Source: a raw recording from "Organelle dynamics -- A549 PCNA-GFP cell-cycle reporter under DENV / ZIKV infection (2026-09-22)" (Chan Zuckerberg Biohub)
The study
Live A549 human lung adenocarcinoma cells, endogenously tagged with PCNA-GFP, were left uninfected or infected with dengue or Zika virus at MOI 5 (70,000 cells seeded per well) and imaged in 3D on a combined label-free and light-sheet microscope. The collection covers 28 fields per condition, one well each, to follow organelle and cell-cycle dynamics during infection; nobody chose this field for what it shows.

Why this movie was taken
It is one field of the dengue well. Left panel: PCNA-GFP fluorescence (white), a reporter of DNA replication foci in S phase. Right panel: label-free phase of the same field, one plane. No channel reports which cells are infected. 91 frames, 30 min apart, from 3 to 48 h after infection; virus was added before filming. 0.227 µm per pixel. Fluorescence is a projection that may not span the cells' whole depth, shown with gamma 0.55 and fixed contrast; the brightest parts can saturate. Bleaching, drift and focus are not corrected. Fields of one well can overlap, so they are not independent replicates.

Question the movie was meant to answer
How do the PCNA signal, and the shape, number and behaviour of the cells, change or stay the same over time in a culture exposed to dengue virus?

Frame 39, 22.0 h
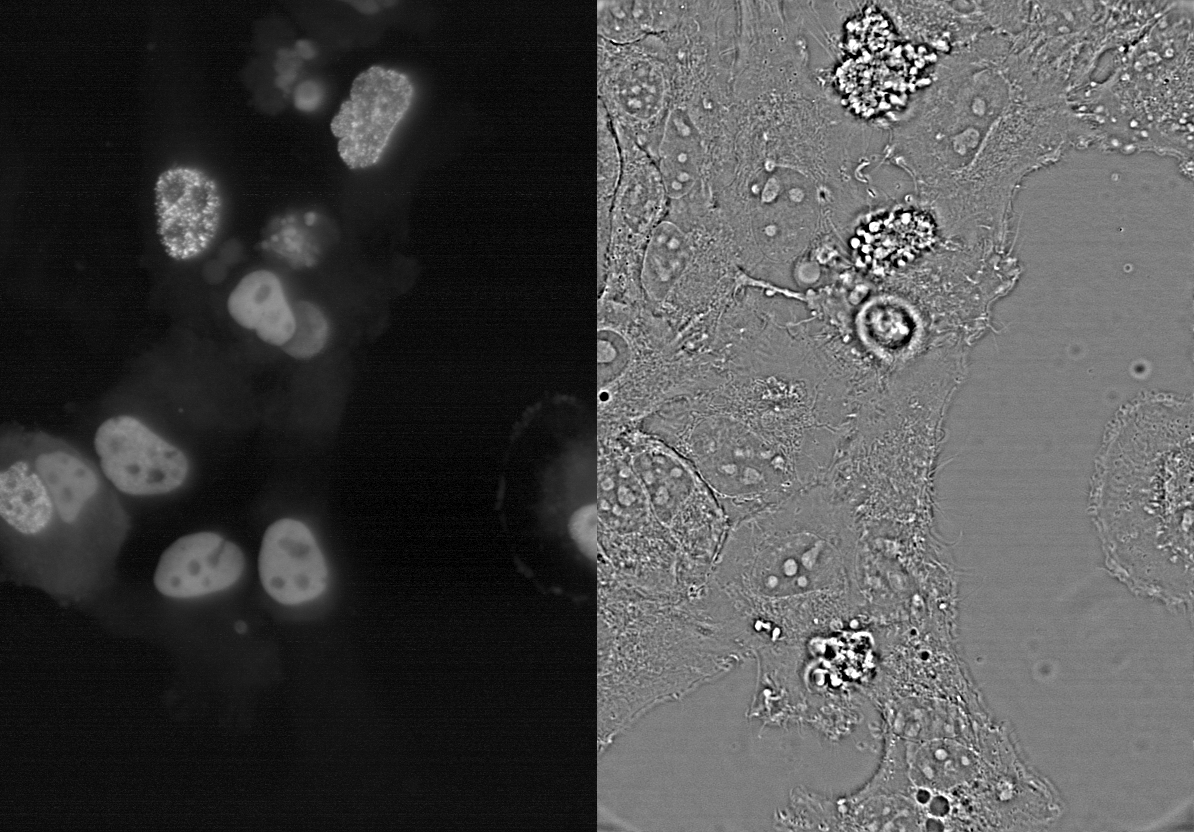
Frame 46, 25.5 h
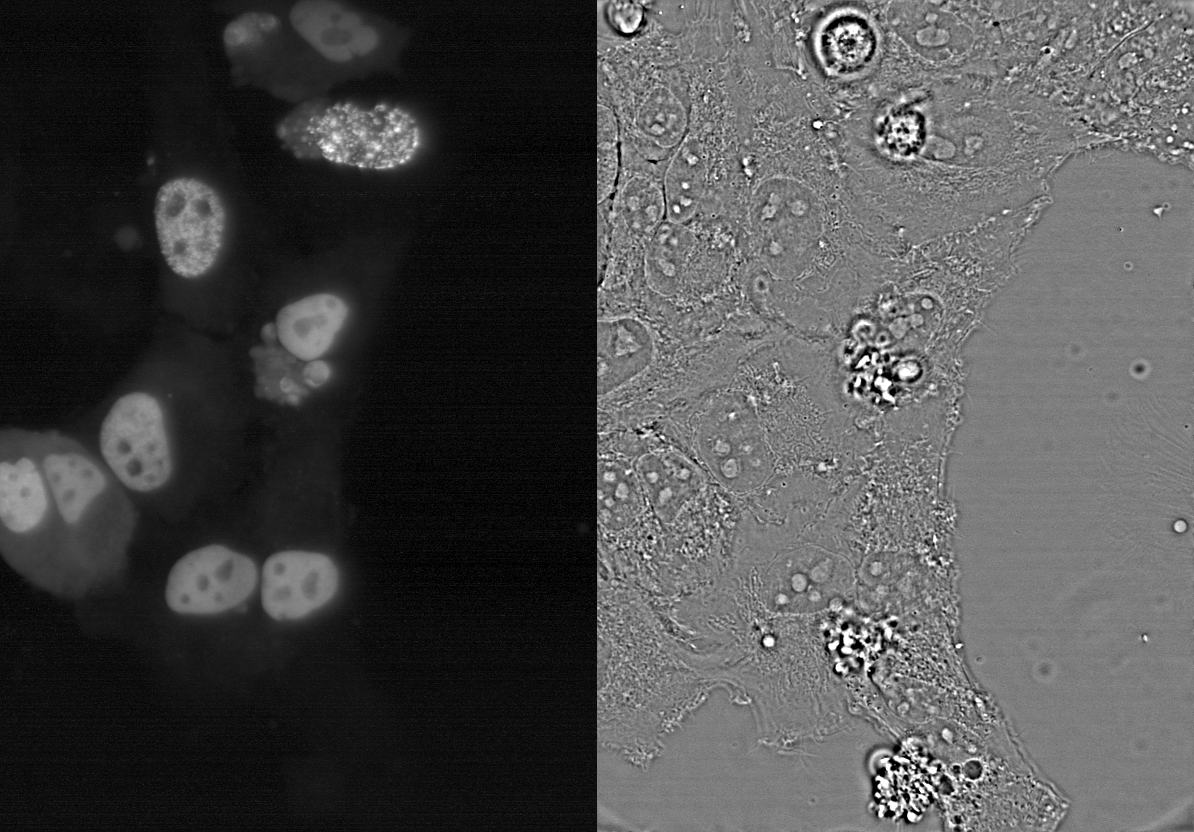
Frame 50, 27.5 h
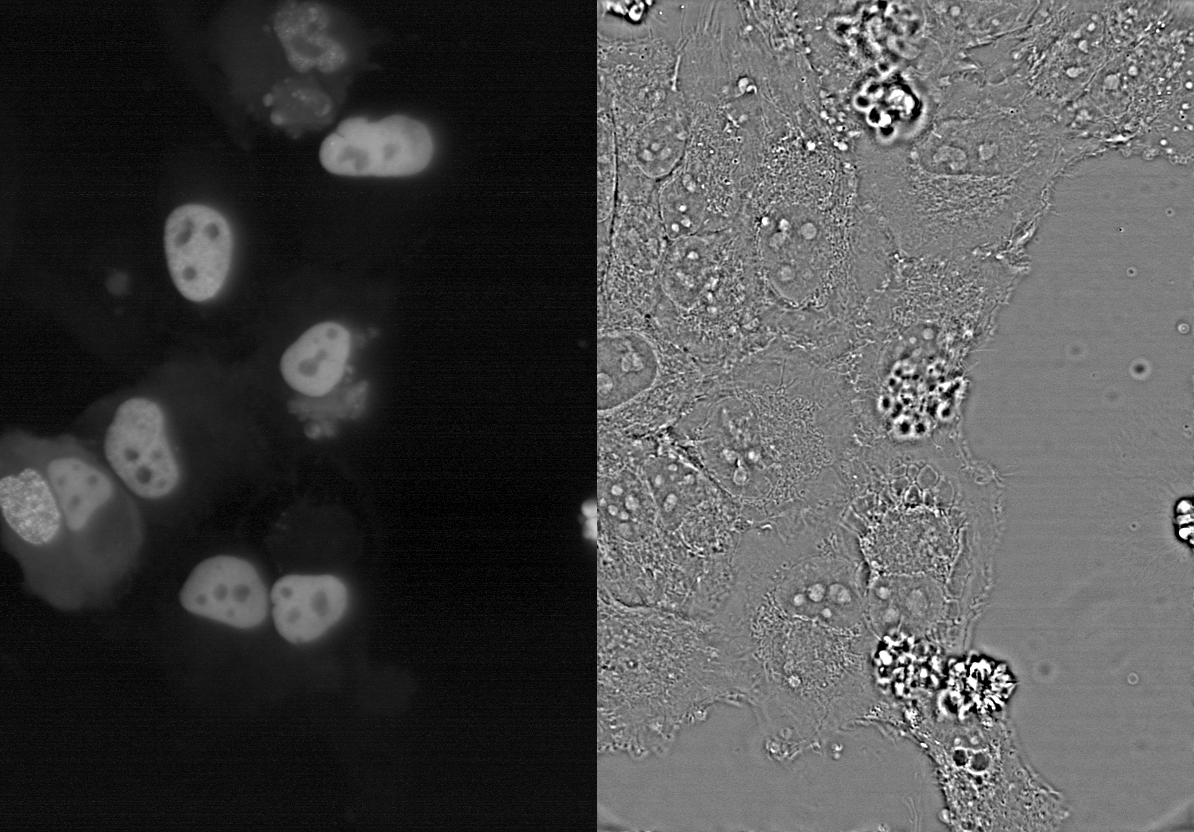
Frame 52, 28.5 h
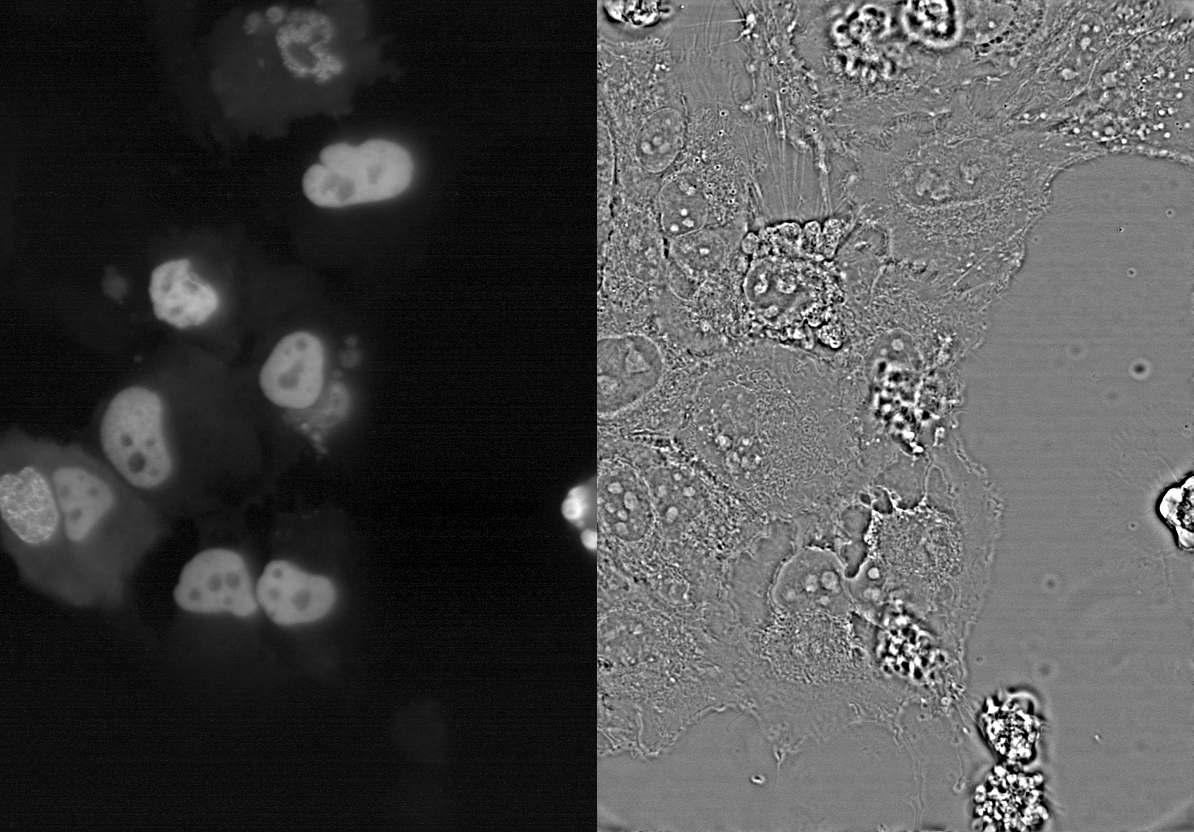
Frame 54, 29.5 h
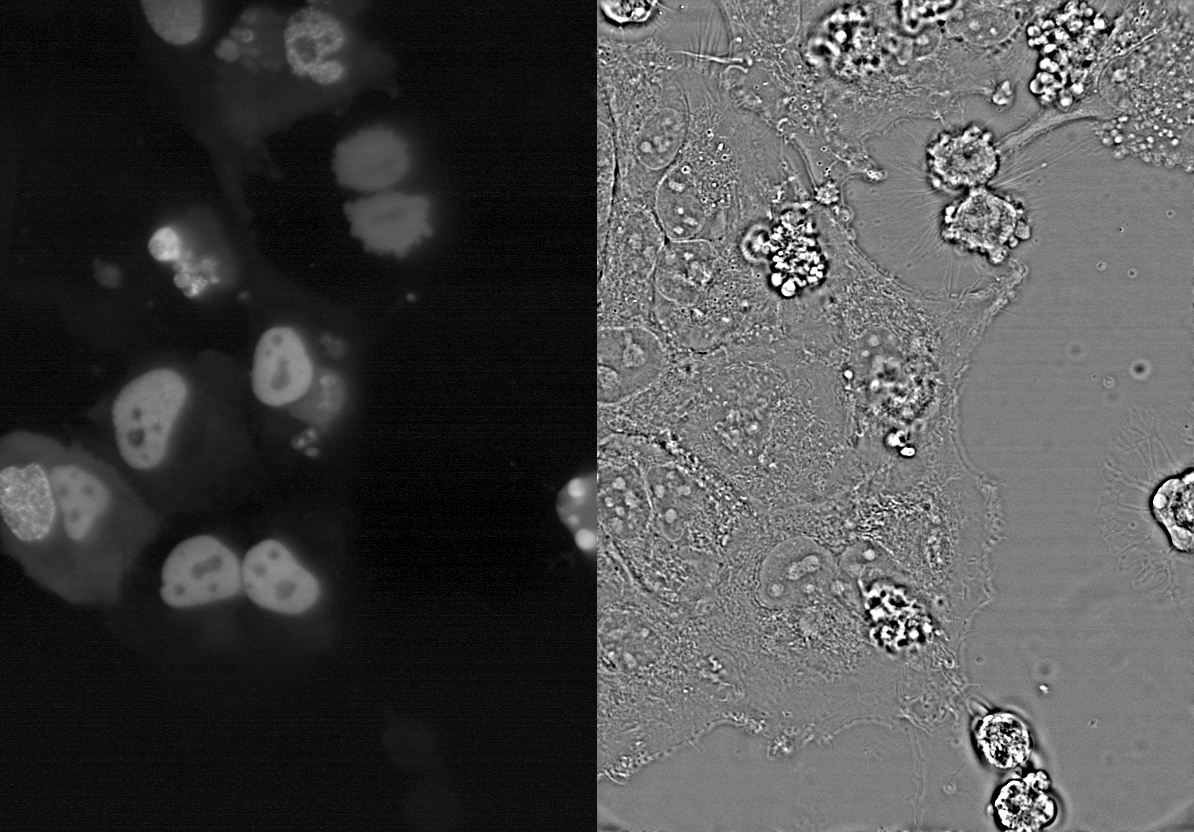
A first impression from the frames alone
PCNA foci come and go twice in one nucleus before it dies. Seen: the nucleus is uniform at 21.5 h, full of foci at 22.0 h, nearly smooth at 23.5-24.5 h, focal again at 25.5-27.0 h, smooth at 27.5 h and shrunken in a blebbing cell at 28.5 h. Nearby nuclei hold sharp foci while this one fades, so a general focus loss is unlikely. Known: ordinary S phase is not expected to switch clamp loading off and on. Inference: repeated stall and restart, oscillating CDK activity or damage-driven loading, ending in death once the second attempt fails.

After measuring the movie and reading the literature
DNA copying stops and restarts in dengue-exposed cells
In two fields of one dengue-exposed culture, 8 of 13 cells began copying their DNA and then lost almost all visible copying sites partway, and 4 of those 8 lit them up again hours later, whereas 0 of 16 uninfected cells did so; infection of the individual cells was not tested.

No synthesis label, infection marker or second well exists here, so what follows is a pattern of PCNA, and its cause is untested.

A cell about to divide must copy its genome once, and PCNA gathers into foci wherever copying is under way. The first reader saw one nucleus in a dengue-exposed culture whose foci appeared, faded, returned and faded before the cell died. The pixels bear this out. Focus contrast is flat through G1 (0.044-0.052), jumps to 0.177 at 22.0 h, falls to 0.057-0.061 at 24-25 h, returns to 0.10 at 26 h, is gone at 27.5 h, and the cell is blebbing at 28.5 h. The nucleus keeps its size and brightness, its nucleoli stay sharp, and neighbours hold strong foci in the same frames. The projection could hide weak foci, but these checks and the clean controls make it a poor explanation.

Uninfected cells change how this should be read. Their S phase begins with a similar sudden burst, dips, climbs to large late foci and ends abruptly. The first flash is therefore ordinary S entry and a shallow dip is normal. In 16 uninfected nuclei followed from S entry the dip never went below 31% of the burst, and every one reached the late pattern. In two dengue fields 8 of 13 nuclei dropped to 15% or less without reaching it. A second measure agrees and a third does not. Matching entry times, or dropping an apparent sister and an edge nucleus, leaves the contrast in place. Four of the eight lit up again, two strongly and two weakly. One gave a single flash at 18 h and stayed smooth for 30 h. Five had normal S phases. A Zika field holds one similar but truncated case.

The best reading is that DNA synthesis stalls midway, PCNA leaves the forks, and some cells partly resume. Such loss and reloading has been filmed with hydroxyurea (PMC11765805), so the kind of event is known. I found no report of it in flavivirus-exposed cells. Dengue represses host translation in A549 cells, a plausible cause, but checkpoint or CDK withdrawal fits as well.

The link from a failed second attempt to death does not generalise: one nucleus faded twice and survived to 48 h, two were interrupted once and survived, and two died after a single interruption.

The p value of 0.0003 assumes independent cells, and they share one well and some a mother. The decisive test is to score all 84 fields with this trace, using viral antigen and EdU at the end point.

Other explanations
1. Normal S-phase texture (entry burst, fine mid-S pattern, coarse late pattern). Explains the first burst and part of the dip. Rejected as the full explanation: 0 of 16 uninfected troughs fell below 31% of the burst range, while 8 dengue nuclei fell to 15% or less and lacked the late-S peak. 8%.
2. Focus, projection or display artefact. The projection may not span the whole nucleus, and it could hide weak or out-of-range foci; no stack was available. But neighbours keep foci in the same frames, nuclear intensity and area hold, nucleoli stay sharp, and uninfected fields with the same projection show none. Fixed gamma was undone. Frame sampling (30 min) could only shorten or miss gaps, not create them. 4%.
3. DNA-damage or repair loading of PCNA. The first burst matches S entry in shape, size and abruptness, so unlikely; the second, weaker episode (25.5-27 h) could be. 15% for the second episode.
4. CDK oscillation or p21-driven withdrawal from S phase. Not separable from stalling with one reporter; about 25% as the mechanism.
5. General sickness, pre-apoptotic decline, or factors from dying neighbours rather than infection of that cell. Neighbours were dying at 21-22 h; but 3 of the 8 interrupted cells lived to 48 h. Open, about 30%.
6. Well or light effect. Uninfected fields had the same schedule and show none, but one well per condition cannot exclude a well effect. 15%.
7. Tracking swaps. All 8 were checked by eye in montages or crops; each is one continuous nucleus through the interruption. 1%.

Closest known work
Nearest opened: PMC11765805 (selected passages): live PCNA/RPA1 in HeLa, PC3 and DU145; hydroxyurea quickly removes PCNA from foci and restoring nucleotides restarts forks in the same cell. Same: reversible loss of foci within one S phase. Differs: imposed drug, minutes scale, no virus. What is left as new: the same kind of loss and return arising without a drug, over hours, in 8 (return in 4) of 13 nuclei of a dengue-exposed culture.
PMC5225315 (opened, passages): DENV and ZIKV repress host translation, including DENV in A549; progressive over 48 h. Same virus type and cell line; DNA replication is not among the passages read.
PMC13462168 (opened, passages): DENV-4 gives DNA damage and reduced DNA-repair transcripts at day 5. No live S-phase tracking in passages read.
PMC9093132 (opened, passages): ZIKV in neural progenitors gives DNA damage without Chk1/Chk2 activation and unscheduled mitosis. Different phase and cell type.
PMC9937006 (not opened; abstract): coronavirus proteins interact with host DNA polymerase delta; S-phase arrest.
PMC3447815 (not opened; abstract): live PCNA patterns define early, mid and late S.
PMC6914801 (not opened; abstract): ATAD5 removes PCNA from stalled forks and promotes restart.

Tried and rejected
Raw automatic calls of "interrupted" included false ones, removed by eye and not blind. Main 8 and second-field 4 are dead or rounded cells. Main 6's first end is a left-truncated episode already at a late-S level (0.205), and one uninfected case (field 0141, track 24) was a late-S end cut off by the movie start. Later foci on the reported track (29-32 h) are the dying nucleus; the 32 h episode of second-field 1 is death; the 41 h rise in second-field 0 is mainly one bright spot. Zika tracks 7, 11 and 12 were flagged but not counted: start unseen, bright crowded nuclei or death nearby. Zika 14 (on to 31, dim 31.5-33.5, on again from about 34 h) is kept as weak support. Field overlap test gave inconsistent shifts, no better than between wells: none detected, none excluded. The 98th-percentile measure failed to separate the groups. The sister reading for main 0 and the reported nucleus comes from the 10.5-12 h frames.

